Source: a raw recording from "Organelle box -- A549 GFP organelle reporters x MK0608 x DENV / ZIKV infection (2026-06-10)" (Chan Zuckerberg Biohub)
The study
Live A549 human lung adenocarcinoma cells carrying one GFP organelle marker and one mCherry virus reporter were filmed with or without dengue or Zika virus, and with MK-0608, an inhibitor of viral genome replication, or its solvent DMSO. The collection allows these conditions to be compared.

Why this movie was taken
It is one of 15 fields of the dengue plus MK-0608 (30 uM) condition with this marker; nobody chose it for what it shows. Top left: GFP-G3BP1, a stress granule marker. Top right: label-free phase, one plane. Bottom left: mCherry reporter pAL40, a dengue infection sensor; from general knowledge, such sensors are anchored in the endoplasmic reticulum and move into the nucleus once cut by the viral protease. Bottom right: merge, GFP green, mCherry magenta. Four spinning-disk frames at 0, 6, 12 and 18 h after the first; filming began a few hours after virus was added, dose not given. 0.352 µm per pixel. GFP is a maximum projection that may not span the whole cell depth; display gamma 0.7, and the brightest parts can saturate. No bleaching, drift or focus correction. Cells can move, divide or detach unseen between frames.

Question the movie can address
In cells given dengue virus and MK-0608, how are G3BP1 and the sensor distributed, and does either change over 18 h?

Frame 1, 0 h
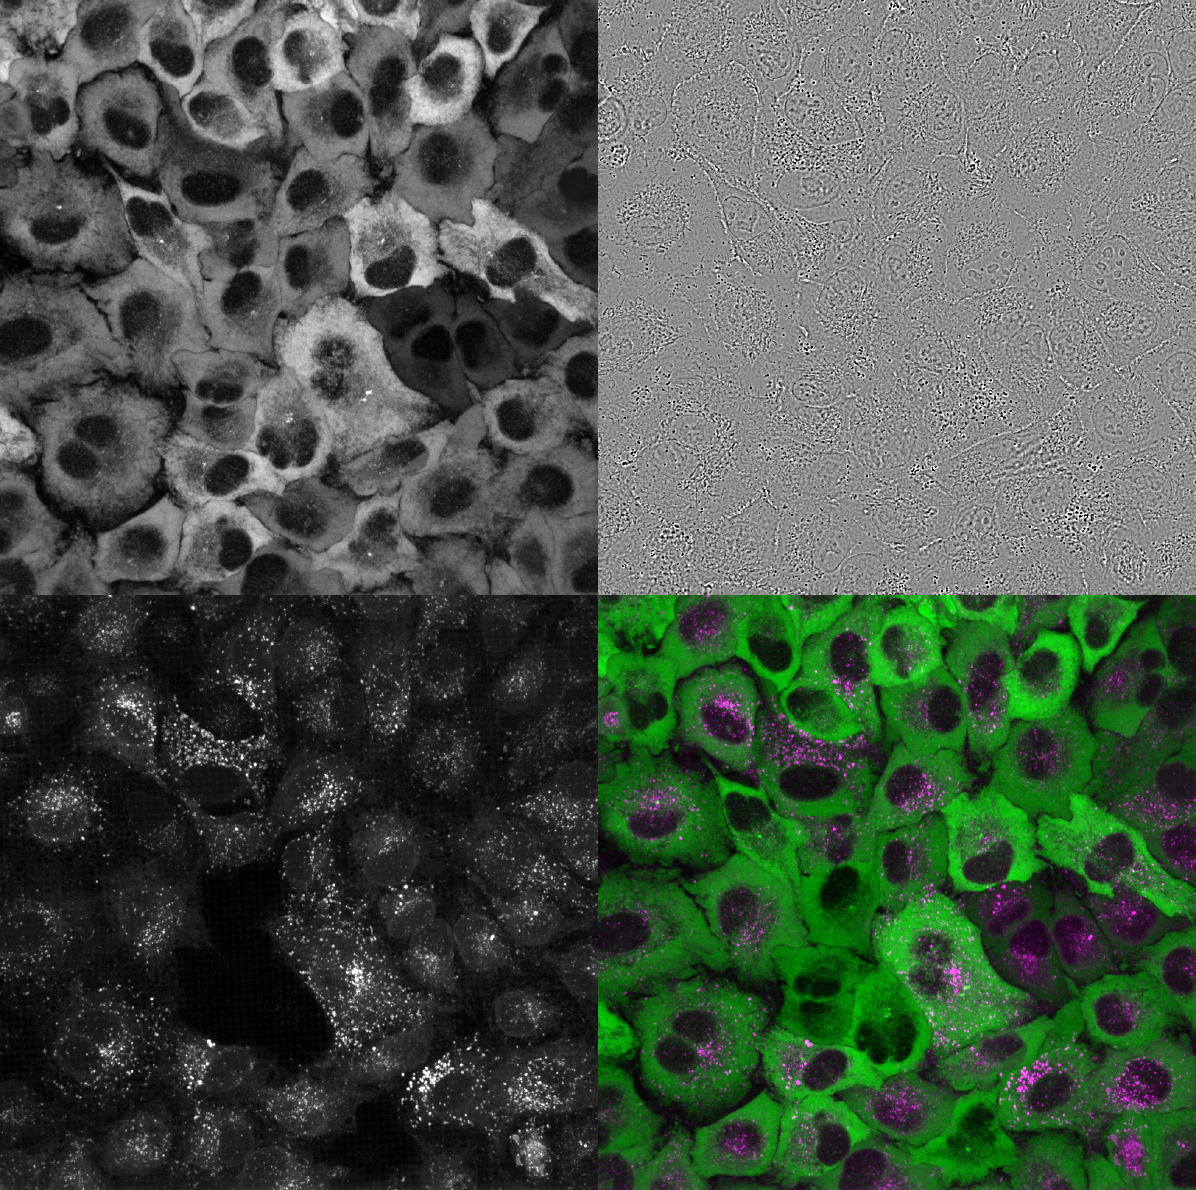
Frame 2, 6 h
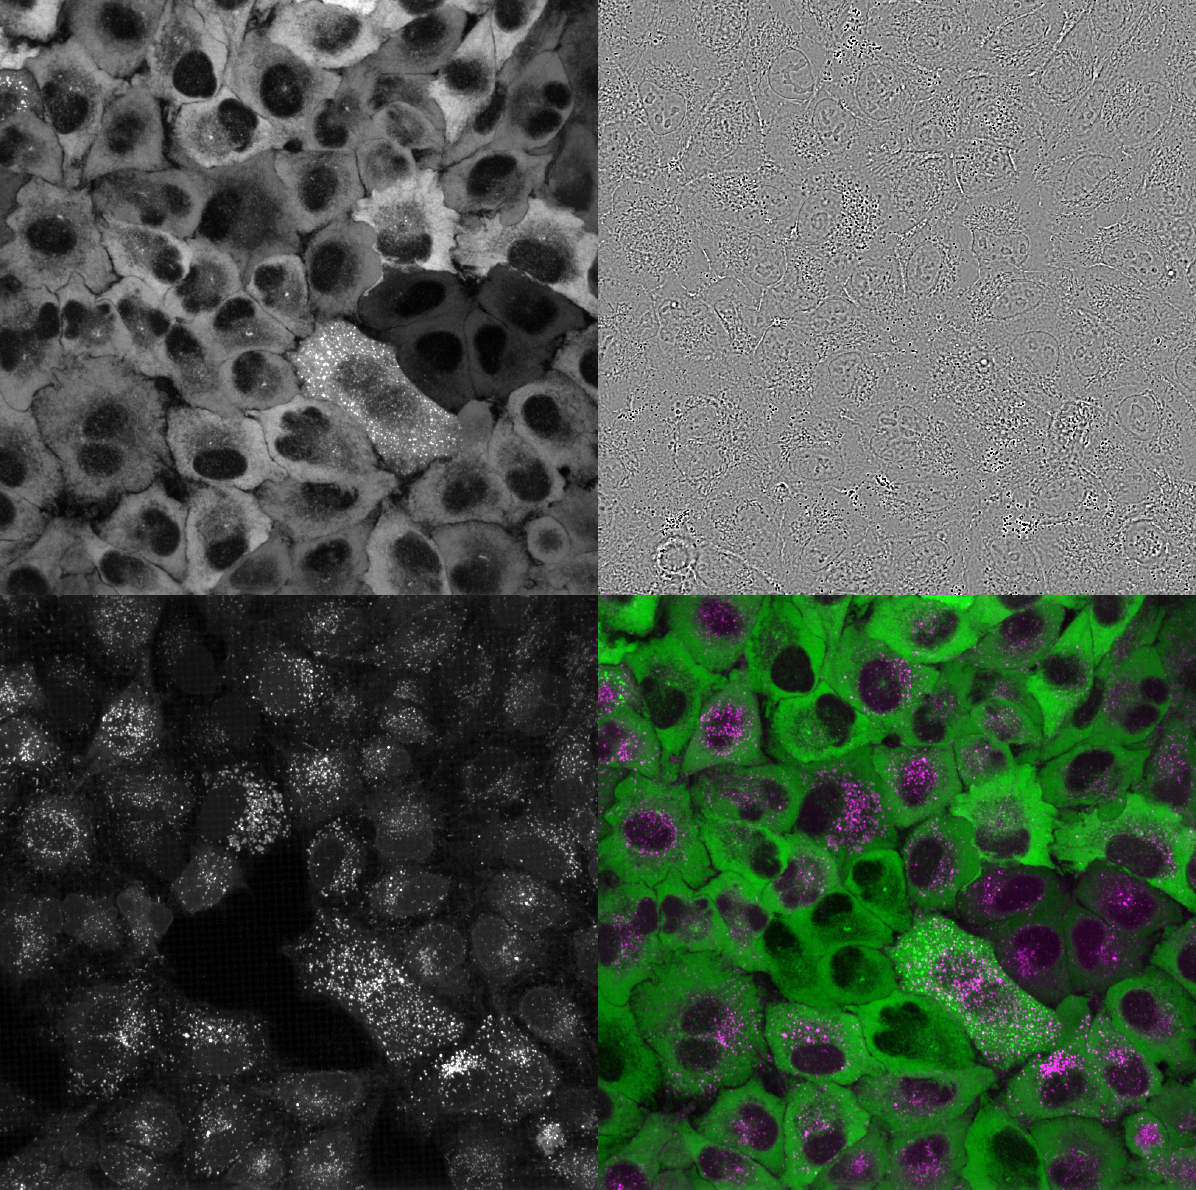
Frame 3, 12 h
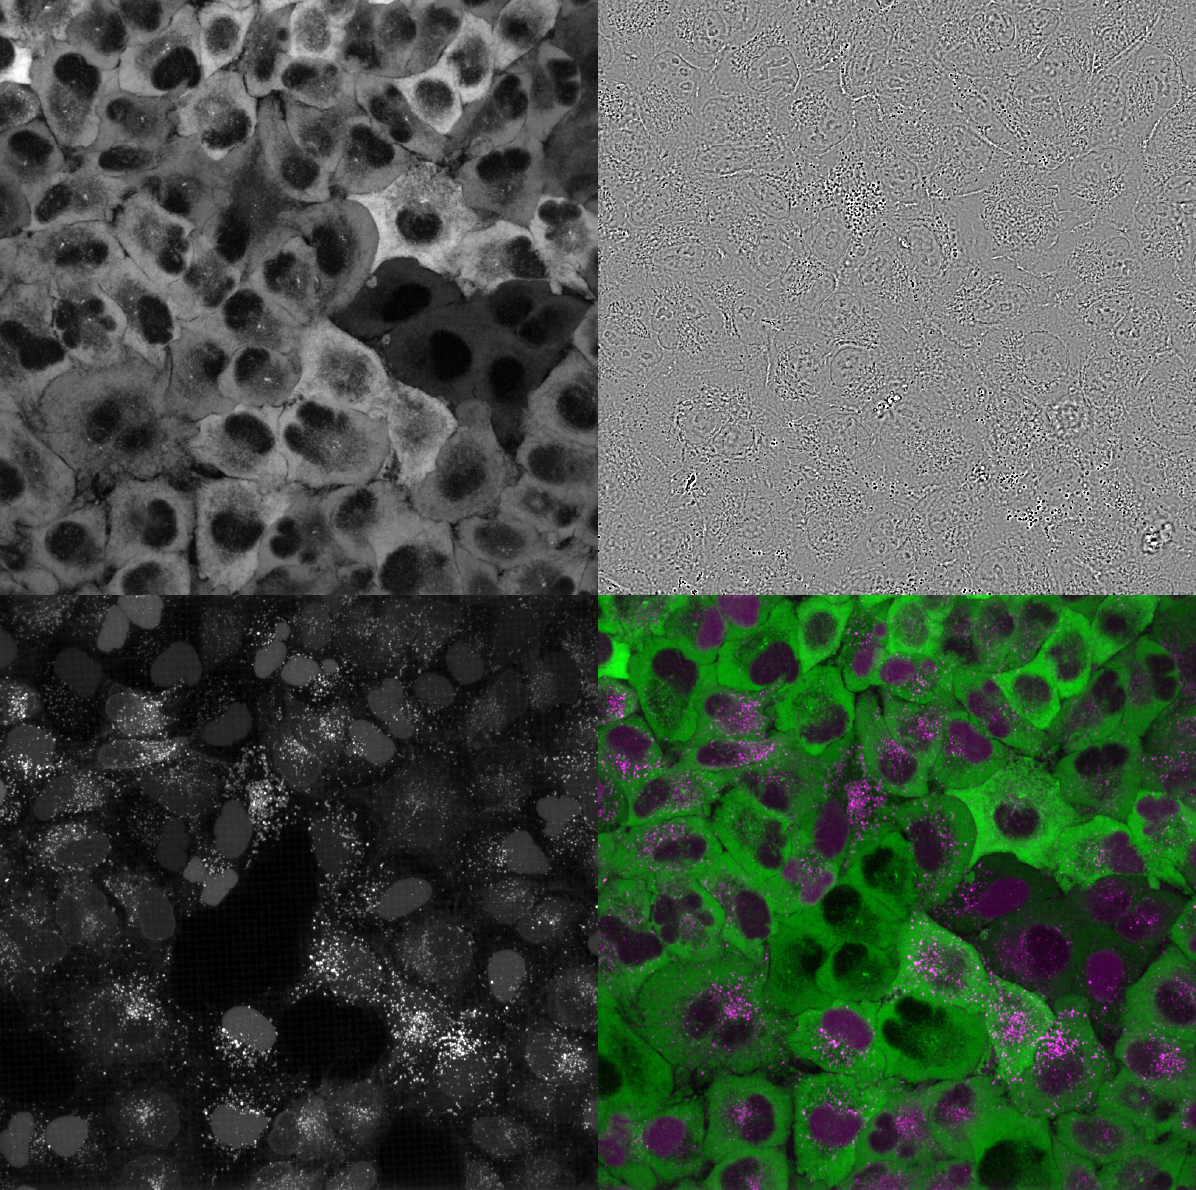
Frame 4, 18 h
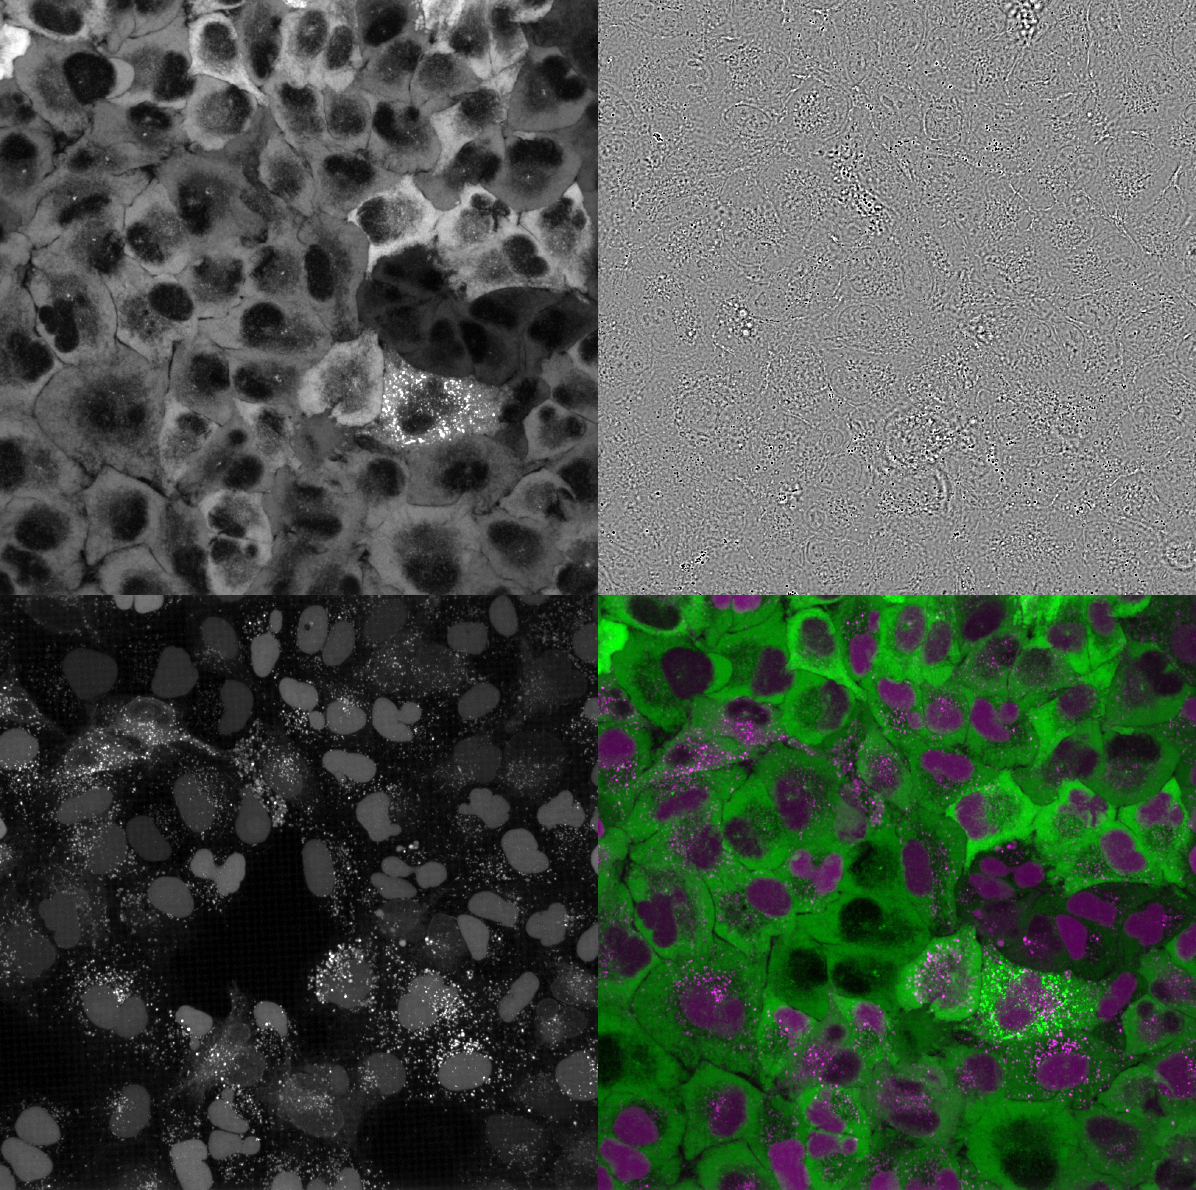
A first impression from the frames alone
G3BP1 condensation appears, dissolves and reappears in what is probably one lineage. Seen: the cell has a few specks at 0 h and is full of small foci at 6 h. Two smooth bright cells sit there at 12 h, and one bright cell there is packed with coarser foci at 18 h. Established: stress granules can oscillate in hepatitis C virus-infected cells given interferon, and mitosis usually disassembles granules. Inference: this may be repeated stress in a cell line with a low condensation threshold, with an unseen division resetting the first episode. The first episode preceded visible sensor release and the second accompanied it, so the two may have different triggers.

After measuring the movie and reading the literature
Stress-granule-like dots come, go and return in cells
In one drug-treated culture given dengue virus, a cell filled with stress-granule-like dots, two dot-free cells (probably its daughters) stood in its place six hours later, and one of the two was full of dots again after another six hours.

What cannot be settled comes first. Frames are 6 h apart, no mitosis was caught, and no second granule marker or drug test exists. Daughter identity, granule identity and viral cause are inferences.

The sequence itself is there, once. Beside the G3BP1-poor cluster a smooth cell (foci holding 0.6% of its G3BP1) has 102 foci at 6 h (7.8%). Two smooth cells stand there at 12 h (0.3% each), and at 18 h one has 58 coarser foci (17.5%) while the other has few (0.9%). The order survives three thresholds and two outlines. Bleed-through, drift and focus do not explain it; the bleed-through test is weaker at 18 h. The maximum projection could hide or blur small foci and prevents a test of GFP conservation, but a projection does not make over a hundred foci vanish from a cell that stays in view. The panels are rescaled and partly saturated, so percentages are approximate.

The lineage is likely: one cell is replaced by two, with the same neighbours and the same abundant mCherry puncta. Summed GFP falls and rises, which neither supports nor excludes a split.

The first reader proposed that division reset the first episode. It may have, but it is not required. Of 8 granule-filled cells followed by eye in four infected movies, 4 cleared within 6 h, 1 declined and 3 kept granules; 3 of the 4 clearances showed no division. One was under vehicle, so MK-0608 is not needed either. The cells were chosen for being followable, and one match rests on position and dim sensor, so this shows that clearing occurs, not how often.

Granule-filled cells were present in 4 of 4 infected and 0 of 2 uninfected movies. The uninfected vehicle movie has as much bright G3BP1 area as the main one, but the uninfected MK-0608 movie has little, so the drug-matched control is weak. Wells are few and may differ for other reasons.

Two triggers cannot be tested. The sensor is unclear at 6 h and released at 18 h here, but elsewhere release came before granules, or was never visible in a cell that made and lost them.

Intermittent granules in this virus family are known. PMC5225315 says that dengue-infected Huh7 cells showed few sporadically oscillating granules, although its own fixed assay found none. The primary paper could not be opened. What is left as new is a single probable lineage, in A549 with MK-0608, whose episodes straddle a division and recur in one of two cells. Recurrence is a fair word, oscillation is not. Filming every few minutes with tracking, plus eIF3 staining and cycloheximide, would decide.

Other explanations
1. Division cleared the first granules and re-entry is a separate event in one daughter: about 0.4, compatible with the above. For: one cell becomes two in that interval. Against its being necessary: 3 of 4 clearances had no visible division. 
2. Unrelated cells moved into the site: about 0.15. For: 6 h gaps, no mitosis seen, summed GFP not conserved. Against: same neighbours and same rare bright, puncta-rich look, small field shifts. 
3. Spontaneous condensation from high GFP-G3BP1: about 0.15. Against: the uninfected DMSO movie has as much bright area (local GFP at least 0.40 in 8-15% of the field, against 6-11% in the main movie) and no granule-filled cells; dimmer cells form granules in infected wells. For: the drug-matched uninfected movie has little bright area (0.6-3.1%), so it is a weak control, and only one movie per uninfected condition was opened. 
4. RNase L-dependent bodies or other G3BP1 assemblies: about 0.2, untestable here. 
5. Focus, saturation, bleed-through: under 0.03. 
6. Two different triggers, as the first reader suggested: cannot tell. Sensor release is unclear at 6 h and visible at 18 h here, but in D3_7 release at 6 h came before granules at 12 h, and in one D3_15 cell granules came and went with no visible release.

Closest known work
PMC5225315 (Roth et al. 2017, opened in passages) is the nearest opened: it states that the authors previously found few sporadically oscillating stress granules in dengue-infected Huh7 cells, citing Ruggieri et al. 2012; its own fixed eIF3B assay detected none in dengue-infected Huh7 cells, which goes against a general dengue effect. Same: dengue, intermittent granules in few cells. Differs and left as new: A549, GFP-G3BP1, MK-0608, protease sensor, and one probable lineage with episodes on both sides of a division, recurring in one of two cells. 
PMC3873964 (Ruggieri et al. 2012): not in the open collection, known only through PMC5225315 and the review PMC4996823 (opened in passages), which reports cycles in HCV-infected, interferon-treated Huh7 cells with GADD34 reversing eIF2alpha phosphorylation. 
PMC6613768 (opened in passages): Zika disrupts arsenite-induced granules; no such lineage in the passages read. 
PMC8857493 (abstract only): a flavivirus route to granule disassembly. PMC13426940 (abstract only): RNase L-dependent bodies, basis of rival 4.

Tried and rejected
Bleed-through, with a simulated positive control; focus loss at 12 h; drift; saturation; high G3BP1 alone (drug-matched control weak). A count of foci clusters was rejected because faint specks pass it in uninfected wells. The local-fraction screen has one known miss and one false hit. GFP conservation rejected as a test of division. A blebbed bright body in the uninfected MK-0608 movie at 0 h was taken as a dying cell, not granules. Two further C3_12 granular cells, near (110,280) and (510,570) at 12 h, could not be followed surely and were left out. Not opened, limit of five reached: D3_14, C3_0, 07_001001, 06_001000. My first draft gave clearing in 1 of 3 other infected movies; a check made it 2 of 3.

